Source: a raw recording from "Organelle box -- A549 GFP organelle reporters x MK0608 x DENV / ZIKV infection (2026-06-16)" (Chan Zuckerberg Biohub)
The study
Live A549 human lung adenocarcinoma cells carrying one GFP organelle marker and one mCherry virus reporter are imaged with or without dengue or Zika virus, and with MK-0608 (blocks viral genome replication) or its solvent DMSO.

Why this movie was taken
It is one of nine fields of well A2, the uninfected DMSO control for the TOMM20 set; the other arms are uninfected with 30 µM MK-0608 and dengue with either treatment. It was not chosen for what it shows. Top left: GFP-TOMM20 (mitochondrial outer membrane), maximum projection. Top right: label-free phase, one plane. Bottom left: mCherry pAL40, a dengue infection sensor; from general knowledge, such sensors are anchored in the endoplasmic reticulum and enter the nucleus once cut by viral protease. Bottom right: merge, GFP green, mCherry magenta. Spinning-disk confocal, 0.353 µm per pixel. Only four frames, at 0, 6, 12 and 18 h, so cells can move, divide or detach unseen. The projection may miss part of the cells' depth; gamma is 0.7, bright parts can saturate, and bleaching, drift and focus are uncorrected.

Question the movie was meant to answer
Without virus or drug, how do the mitochondria, the sensor's distribution and the cells look over 18 h?

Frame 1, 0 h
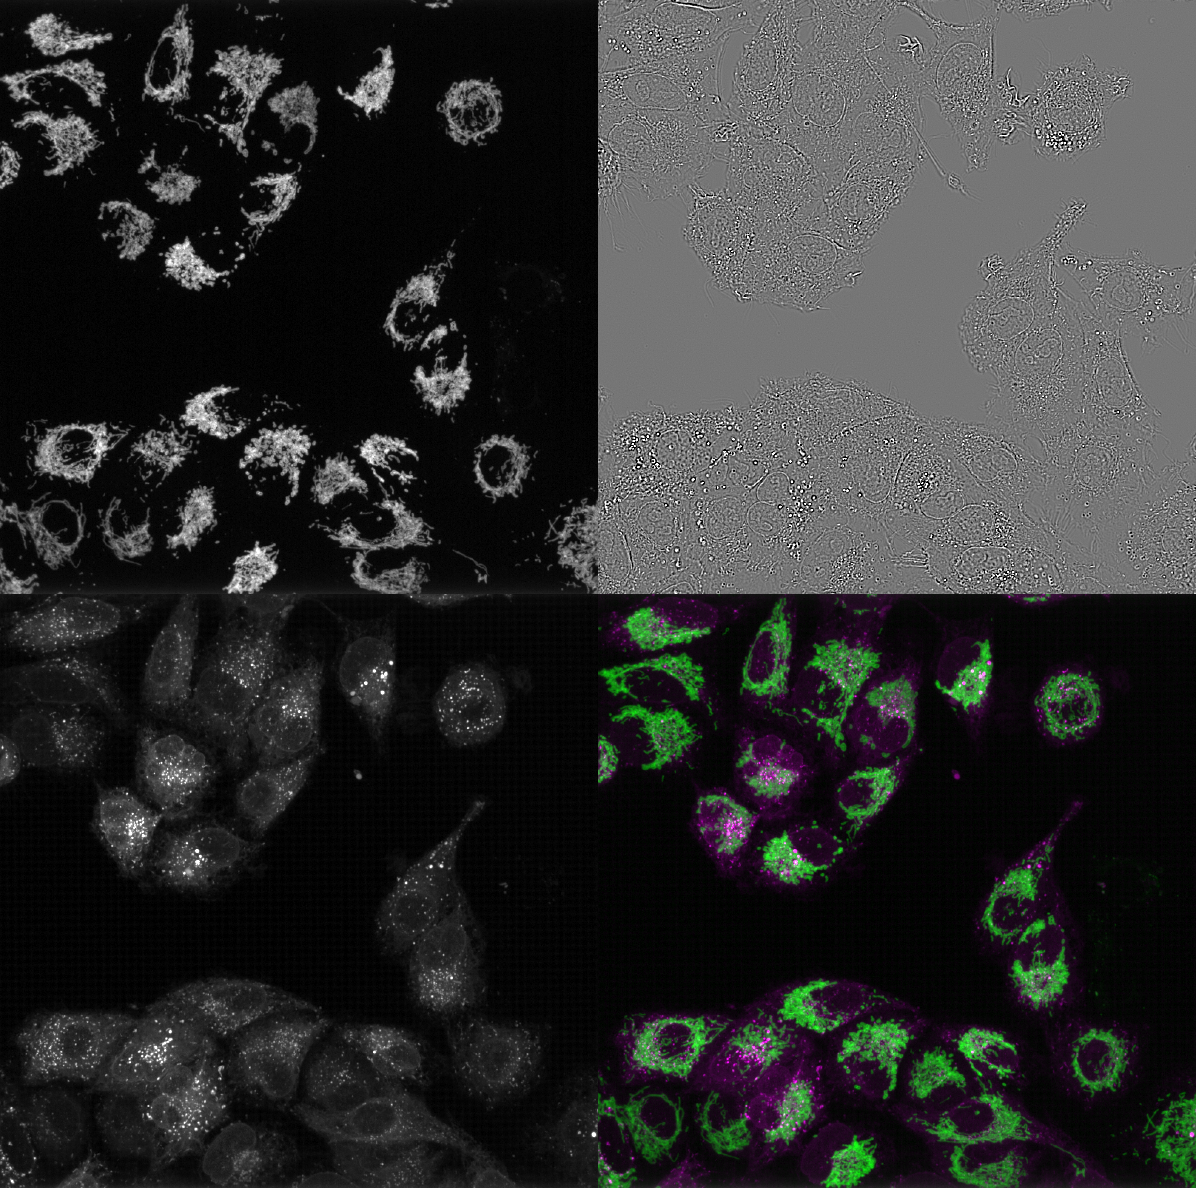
These A549 cells are lung epithelial cells growing as islands, with about a quarter of the field still bare substrate, and this uninfected, solvent-only field shows how they look before virus or drug is considered. GFP-TOMM20, a receptor of the outer-membrane protein import complex, outlines the mitochondria, whose shape reflects the balance of fusion, fission and transport along microtubules. The pAL40 sensor should stay tethered to the endoplasmic reticulum unless dengue protease cuts it and frees mCherry to enter the nucleus. With no protease here, any change over 18 h gives the baseline for culture, imaging and reporter turnover.

At 0 h the cells look mostly healthy: they are spread and in contact, with intact nuclei in phase. Their mitochondria form dense threads, with shorter rods and rings in some cells, gathered around the nucleus or in a crescent to one side. A few cells have dimmer, tightly packed TOMM20 networks, probably from lower expression. An isolated, compact cell with blebs or debris at its edge may be weakly attached or rounding to divide.

The sensor fills the cytoplasm and outlines many nuclei, as expected for reticulum continuous with the nuclear envelope. Nuclear interiors carry a fainter diffuse signal, typically about 0.8 of the surrounding cytoplasm, without strong accumulation. Its bright perinuclear puncta are probably lysosomes or aggregates, since mCherry keeps fluorescing in lysosomes [PMC3931630]. Two cells beside the right-hand group carry almost neither reporter nor GFP, so the culture includes unlabelled cells. Several nuclei are lobed, so that is a starting trait of this line.

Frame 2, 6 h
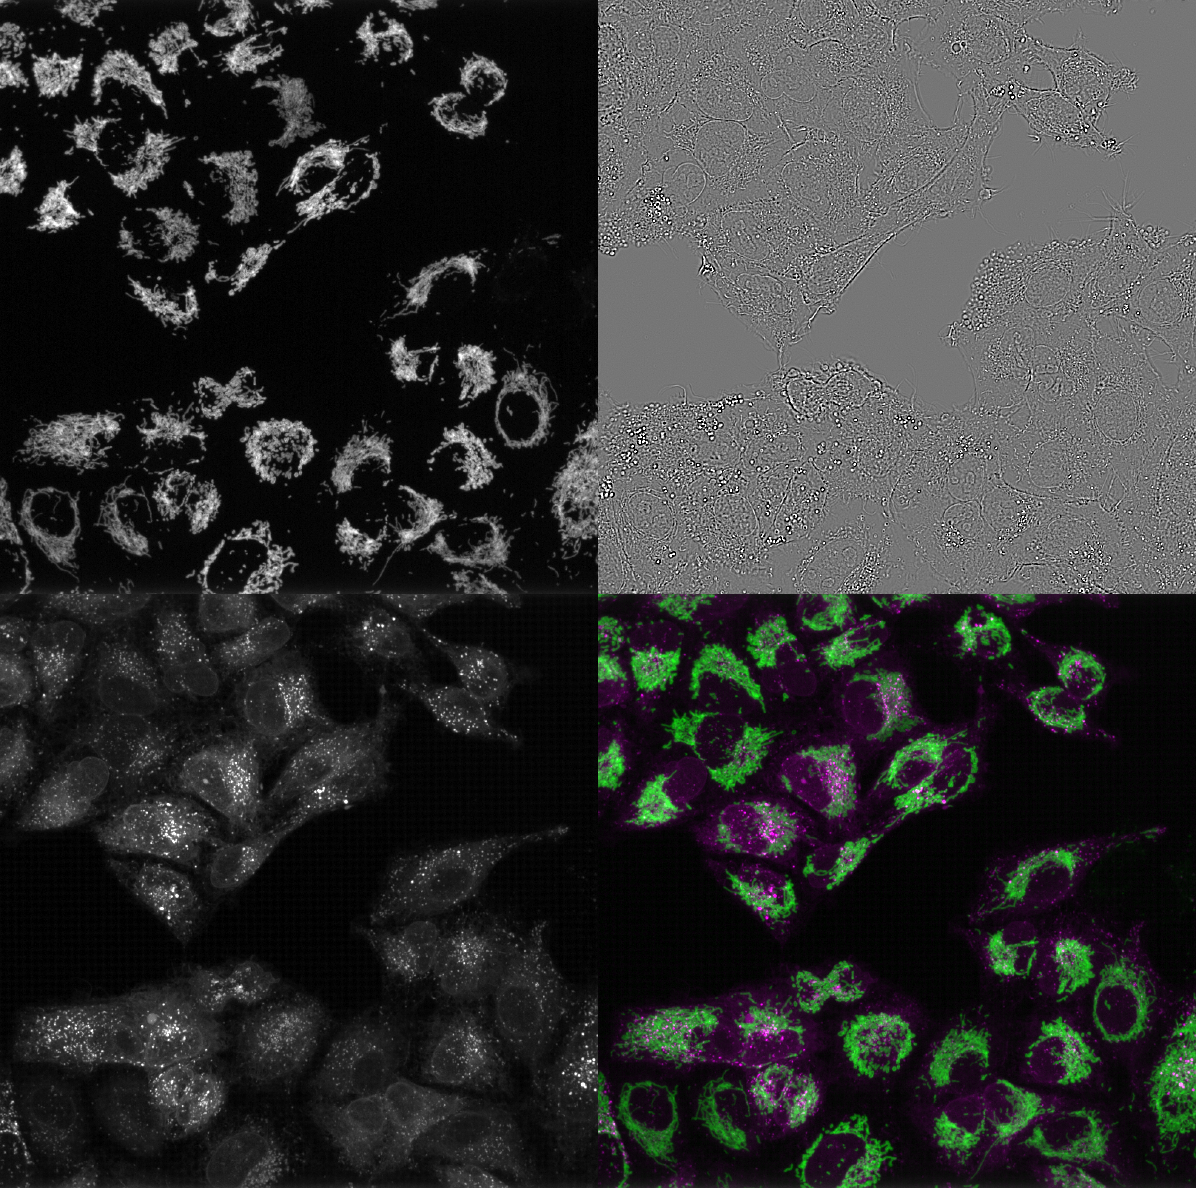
The epithelium is still growing and rearranging, and bare substrate has fallen from about a quarter of the field to about 18%. The islands hold more cells and have spread, and the upper one now tapers to a thin process that reaches the lower island, so motile edge cells are probably closing the gap. At the lower island's margin, a bow-tie of mitochondria pinched in the middle, within a furrowed, blebbing phase outline, suggests a cell in late cytokinesis or newly separated daughters. Two spread cells with facing mitochondrial crescents now lie where the isolated compact cell was. They may be its daughters, which would weaken my concern about poor attachment, but 6 h gaps also allow migration from elsewhere.

The mitochondria remain threadlike in many cells and shorter in others, regrouping around nuclei as cells change shape. A cell with dim TOMM20 sits where a dim one was at 0 h, and its network is still tightly packed, with no sign of progressive damage.

The sensor remains mainly cytoplasmic and punctate. Most nuclei contain a faint diffuse signal, again about 0.8 of the cytoplasm around them, so it has not risen since 0 h. It may come from reticulum above or below the nucleus, or from virus-independent release of mCherry, and belongs to the uninfected baseline.

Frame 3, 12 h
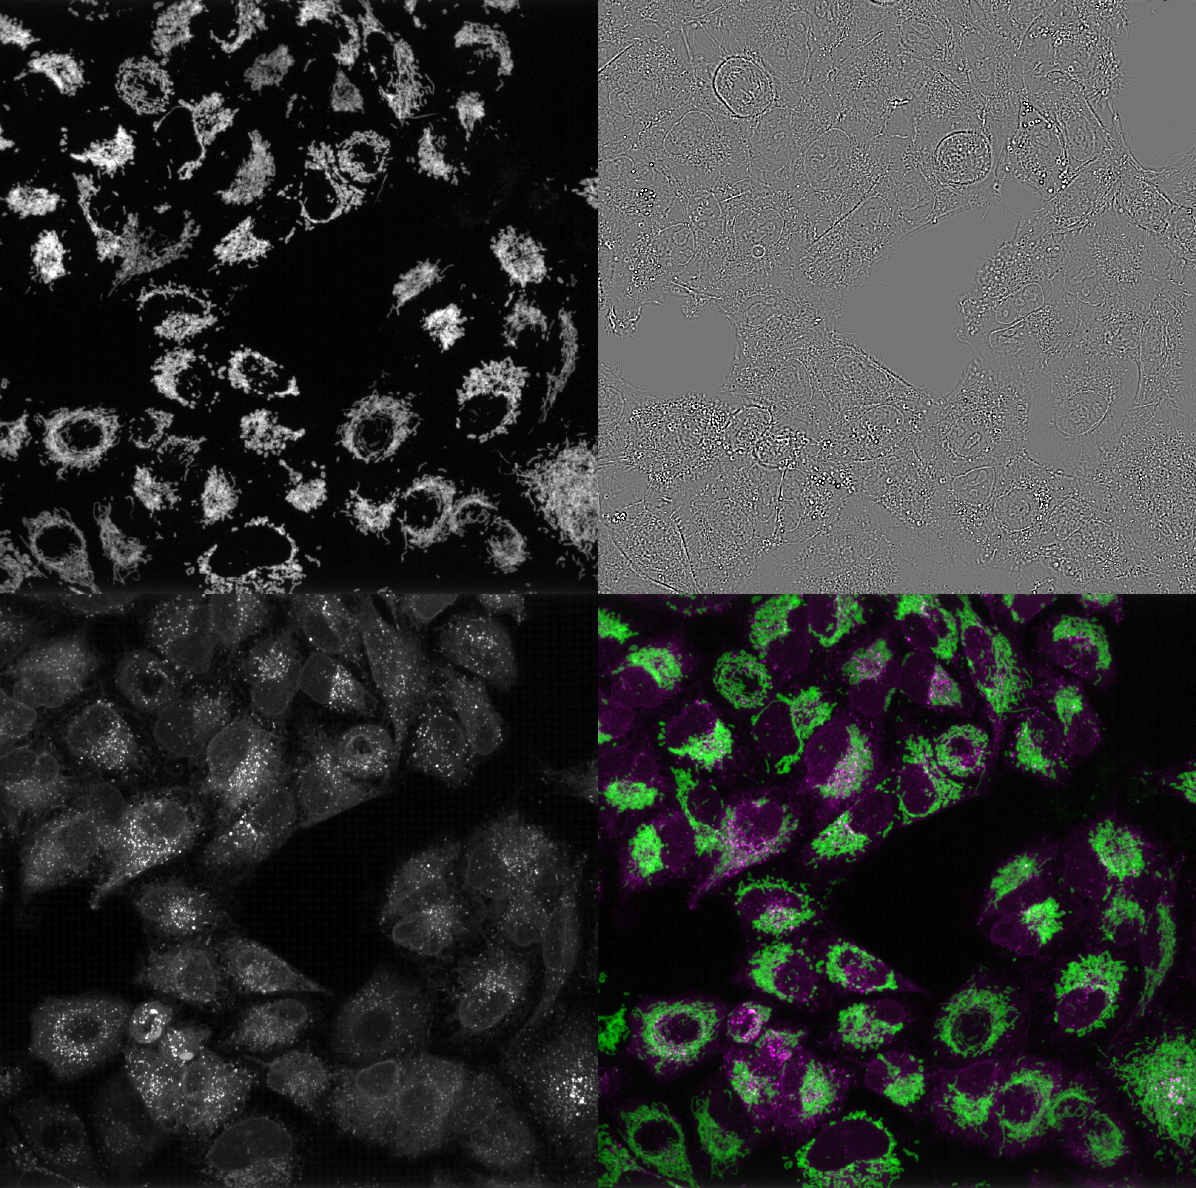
The sheet is closing its gaps through both cell spreading and division, and bare substrate is down to about a tenth of the field. The upper and lower islands have joined across the former thin process, and the upper-right cells now meet the right-hand island, leaving only pockets of bare substrate. A pair of similar cells in the new bridge lies beside the 6 h bow-tie site, supporting division there, though lineage is unproven. Two cells in the upper island have rounded up with sharp phase rims and short mitochondria. In place of a normal large nucleus each has a sensor-poor patch only about 5 to 8 µm across, as expected where condensed chromosomes exclude the reticulum, so both are probably in mitosis, the first more clearly. Mitochondria normally fragment as cells round up to divide, partly through Drp1, which helps share them out [PMC13398926].

Among spread cells, some have shorter rods and small rings while others keep long threads. The mixture is much as it was at 0 h, with no clear field-wide shift towards fission, so variation between neighbours belongs to the uninfected baseline.

The sensor remains mostly cytoplasmic and punctate, with nuclear signal unchanged at about 0.8 of the cytoplasm. Two small, reporter-bright compact cells lie side by side at the lower island's former edge, both still containing mitochondria. They may be dying, poorly attached or recently divided.

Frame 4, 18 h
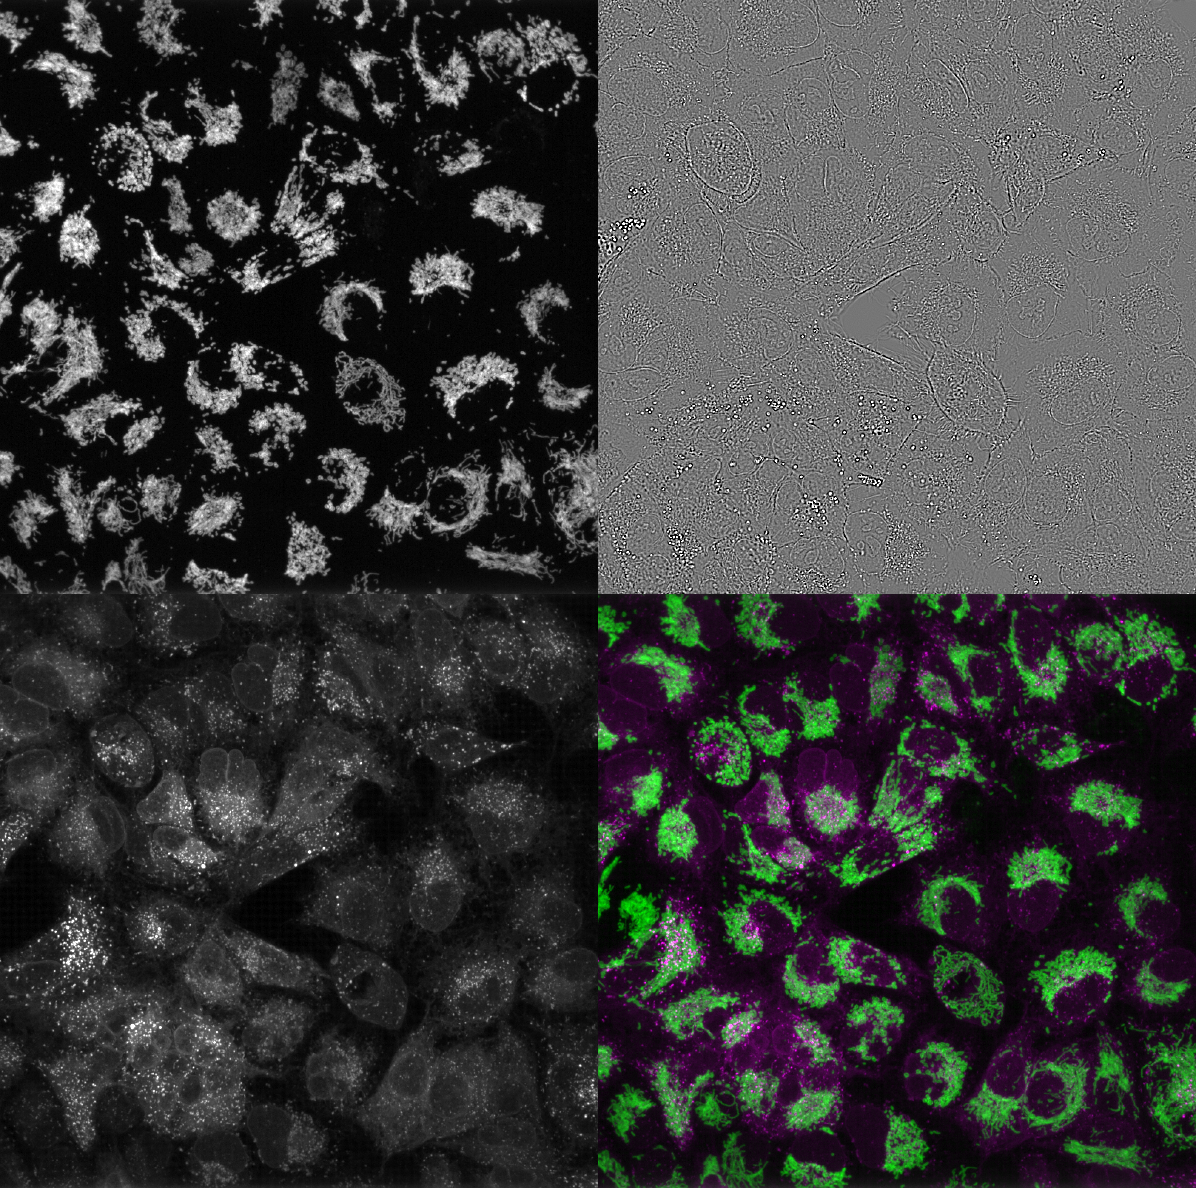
The uninfected cells are completing a nearly continuous sheet, with less than 1% of the field still bare. Over these 6 h, cells from both sides filled most of the large central gap, leaving a small wedge bordered by straight, probably actin-tensioned edges. Several other patches dark in both labels are not holes: phase shows cells there that express almost neither marker. Beside the wedge, a stretched cell has mitochondria in parallel rows, as expected if they follow aligned microtubules.

Division is probably continuing. A sharply rimmed oval cell near the wedge has an irregular sensor-poor patch about 8 µm across, much like the clearer round cell at 12 h. Its mitochondria are still long threads, however, so early mitosis is possible but a compact interphase cell is not excluded. Facing crescents near one earlier round cell may be daughters, but another compact cell nearby leaves this unresolved. One cell has a strongly lobed or multinucleate outline; lobed nuclei were already present at 0 h, so this need not be a new division error.

Mitochondria still range from rods and rings to long threads, without general fragmentation. The sensor remains mainly cytoplasmic and punctate, with nuclear signal at about 0.7 of the surrounding cytoplasm and no sign of rising, consistent with no viral protease. The two small reporter-bright cells are no longer distinct; they may have spread, been cleared or detached.

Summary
A549 cells grow as an adherent epithelial sheet. Edge cells crawl into free space, division adds cells, and mitochondria are repositioned along the cytoskeleton as cells change shape. At 0 h the cells formed separate islands, with about a quarter of the field bare and dense TOMM20-labelled mitochondria, mostly threads, beside or around the nucleus. By 6 h the islands had spread and a thin process linked two of them; a pinched mitochondrial bow-tie suggested recent division. By 12 h the islands had joined, about a tenth of the field was bare, and two rounded cells were probably in mitosis. By 18 h the sheet was nearly continuous, with under 1% bare. Counted nuclei rose from about 38 to at least 55, through some mix of division and immigration that 6 h steps cannot separate. The pAL40 sensor stayed in the cytoplasm and around the nuclear envelope, as expected for an endoplasmic reticulum-anchored protein with no protease to cut it. Its perinuclear puncta persisted, probably as lysosomal mCherry or aggregates.

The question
Without virus or drug, mitochondria stay abundant and perinuclear, ranging from threads to rods and rings in every frame; their overall shape shows no marked shift. The sensor remains mainly cytoplasmic and punctate. Sampled interphase nuclei hold a faint diffuse signal, about 0.8 of the surrounding cytoplasm from 0 to 12 h and 0.7 at 18 h, so it does not build up. By contrast, filled nuclei in a dengue-infected, vehicle-treated field of this experiment reached roughly 2 to 4 times the surrounding signal at 12 h. A related sensor also showed no nuclear rise in uninfected cells [PMC9640912]. A few cells express almost neither label and should not be read as gaps or as uninfected by sensor. The cells spread, multiply and approach confluence, without widespread death. The movie answers the descriptive question clearly for this field, but only partly as a baseline: one field cannot show well-to-well variation, and division or death between frames is missed. Comparisons with infected cells should allow for rising density.

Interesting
1. At 12 h a sharply rimmed round cell in the upper island appears nested against a neighbour whose mitochondria curve around it. Mitotic rounding fits its small sensor-poor centre, but simple overlap or cell-in-cell invasion (entosis) is possible, and in other epithelial cells mitotic rounding can itself lead to entosis [PMC5505699]. Confidence is low; z-stacks with membrane and DNA dyes and frames every 10 min would distinguish them.

2. At 18 h one cell has several nuclear lobes outlined by the sensor, with mitochondria and puncta clustered beside them. A cell much like it was present at 0 h, so lobing is a standing feature of this culture and not something acquired during filming. It may reflect old failed cytokinesis or a lobed nucleus with organelles gathered at the centrosome. The shape is clear, its origin uncertain; DNA, lamin and pericentrin staining plus lineage tracking would test this.

3. Cells in the lower island carry many phase-contrasted granules from 0 to 18 h, as do a few cells elsewhere, while most neighbours have few. They could be lipid droplets, vacuoles or lamellar bodies, since A549 cells resemble alveolar type II cells. The difference is fairly clear, the identity a guess; BODIPY and LysoTracker staining would help, and lipid droplets matter because dengue capsid protein accumulates on them [PMC2760139].

